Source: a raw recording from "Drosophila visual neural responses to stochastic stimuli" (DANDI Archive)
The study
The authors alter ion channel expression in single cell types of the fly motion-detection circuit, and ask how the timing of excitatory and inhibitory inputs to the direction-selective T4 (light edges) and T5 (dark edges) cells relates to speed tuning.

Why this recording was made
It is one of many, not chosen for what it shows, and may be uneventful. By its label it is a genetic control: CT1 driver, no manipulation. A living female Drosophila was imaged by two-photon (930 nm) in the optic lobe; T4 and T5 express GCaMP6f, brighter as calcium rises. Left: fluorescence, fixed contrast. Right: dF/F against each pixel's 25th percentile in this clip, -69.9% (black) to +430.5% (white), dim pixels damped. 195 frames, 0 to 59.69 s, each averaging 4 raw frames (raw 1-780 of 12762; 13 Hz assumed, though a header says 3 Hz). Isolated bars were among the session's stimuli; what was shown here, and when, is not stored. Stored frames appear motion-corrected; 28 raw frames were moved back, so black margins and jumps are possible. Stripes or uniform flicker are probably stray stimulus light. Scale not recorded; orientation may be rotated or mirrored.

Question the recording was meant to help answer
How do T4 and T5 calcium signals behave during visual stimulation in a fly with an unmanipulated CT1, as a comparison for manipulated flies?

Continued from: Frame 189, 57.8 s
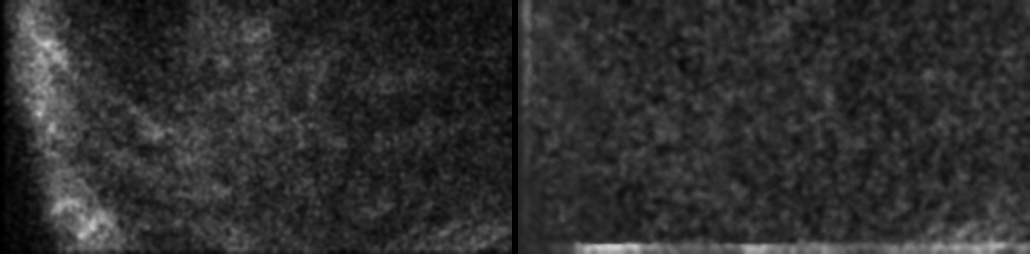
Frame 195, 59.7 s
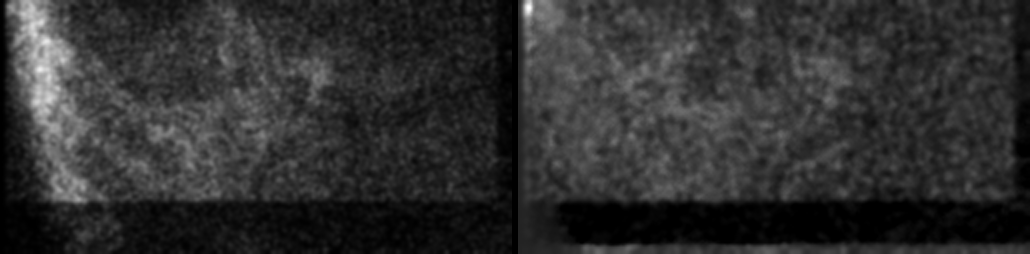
A few T4/T5 processes at the deep edge of the middle field begin another modest calcium rise as the clip ends. A small process there at 58.5 s becomes hooked at 58.8 s and a loop by 59.1 s, in both fluorescence and dF/F, then blurs by 59.7 s. It lies clearly nearer the upper edge than the zigzag that stayed raised from 34 to 46 s, so different cells or branches are involved. Its place and outline instead match the hooked process of 9.5 to 10.8 s, and the ring that stood out near 47 s.

The strands at the far corner are brightest near 58.2 s and fade by 59.1 s as the loop appears. The corner also brightened before the hooked process at 8.9 to 9.5 s, so the same order of activation is probably being repeated. No group lights up between the two sites, so this is not a demonstrated sweep.

The band, arcs and middle field brighten steadily from 57 s with little displacement until the last frame, while the even stray light climbs as well. A common response to a brightening display is the simplest reading, with some depth change not excluded. At 59.7 s the brain moves strongly, leaving the lower clumps out of view and the response's outcome unseen.

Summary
T4 and T5 cells combine fast excitation with offset inhibition, some of it from CT1, so that known motion in a preferred direction raises dendritic calcium. Here they rested between four travelling responses. At 11.4 to 13.2 s and 24.0 to 25.2 s activity passed between neighbouring groups away from the marginal band, through one strip of tissue. At 32.6 to 34.5 s and 44.9 to 46.5 s it passed toward the band, mainly through a parallel strip nearer the upper edge. Along the band itself a rise ran from upper to lower at 11.4 to 12.0 s and from lower to upper at 34.2 to 35.1 s, so much of the band's brightening is probably a calcium response, with slow decay, and not only focus. One small group stayed raised from the third sweep to the fourth. A fifth episode began near 57 s, repeating the order of 8.9 to 9.5 s: far-corner strands, then a hooked process. An even signal, present also outside the brain, was high from about 12 to 20 s and 36 to 46 s and low from 26 to 32 s and 50 to 57 s. It is probably stray display light and lifts the whole dF/F map.

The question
Partly. With CT1 unmanipulated, T4/T5 responses were local and brief, each site in a sweep being bright for well under a second, and they came in an ordered series. Four other flies of the dataset, three of them controls, brightened at about the same times (8 to 13, 23 to 26, 33 to 36, 46 to 49 and from 57 s), so the visual stimulus almost certainly drove these episodes. The stray light suggests that the first and third sweeps came as the display brightened and the second and fourth as it darkened. T4 reports brightening and T5 darkening (PMC5997761), so T4 may dominate the first and third and T5 the second and fourth, but this is an inference. Stimulus times and scale are not stored, so the movie cannot give response delay or speed tuning, separate T4 from T5, or show what CT1 contributes. One fly, with movement near 10 to 11.7, 23, 34.5 to 35.4 and 59.7 s, is a qualitative baseline.

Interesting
First, sweeps in opposite directions used mostly different, parallel strips, and both sweeps in each direction used the same one. Subtypes tuned to opposite directions, sorted into separate lobula plate layers, would produce this. I am confident of the sweeps and their paths, but not of the layers. Timed bars in both directions with subtype-specific labels would test it.

Second, one small group at the deep edge of the middle field stayed raised for about 12 s, between one sweep and the next, while the display was probably bright. Sustained input is likely, with moderate confidence, because its outline stayed stable from 36 s as the band dimmed. Longer and shorter bright intervals, with a calcium-independent red marker, would show whether its duration follows the light.

Third, the marginal band contains rounded profiles, some with dim centres, and its signal decays over one to three seconds. T4/T5 somata with dim nuclei would explain both; confidence is modest. A nuclear marker and a depth stack would settle it.

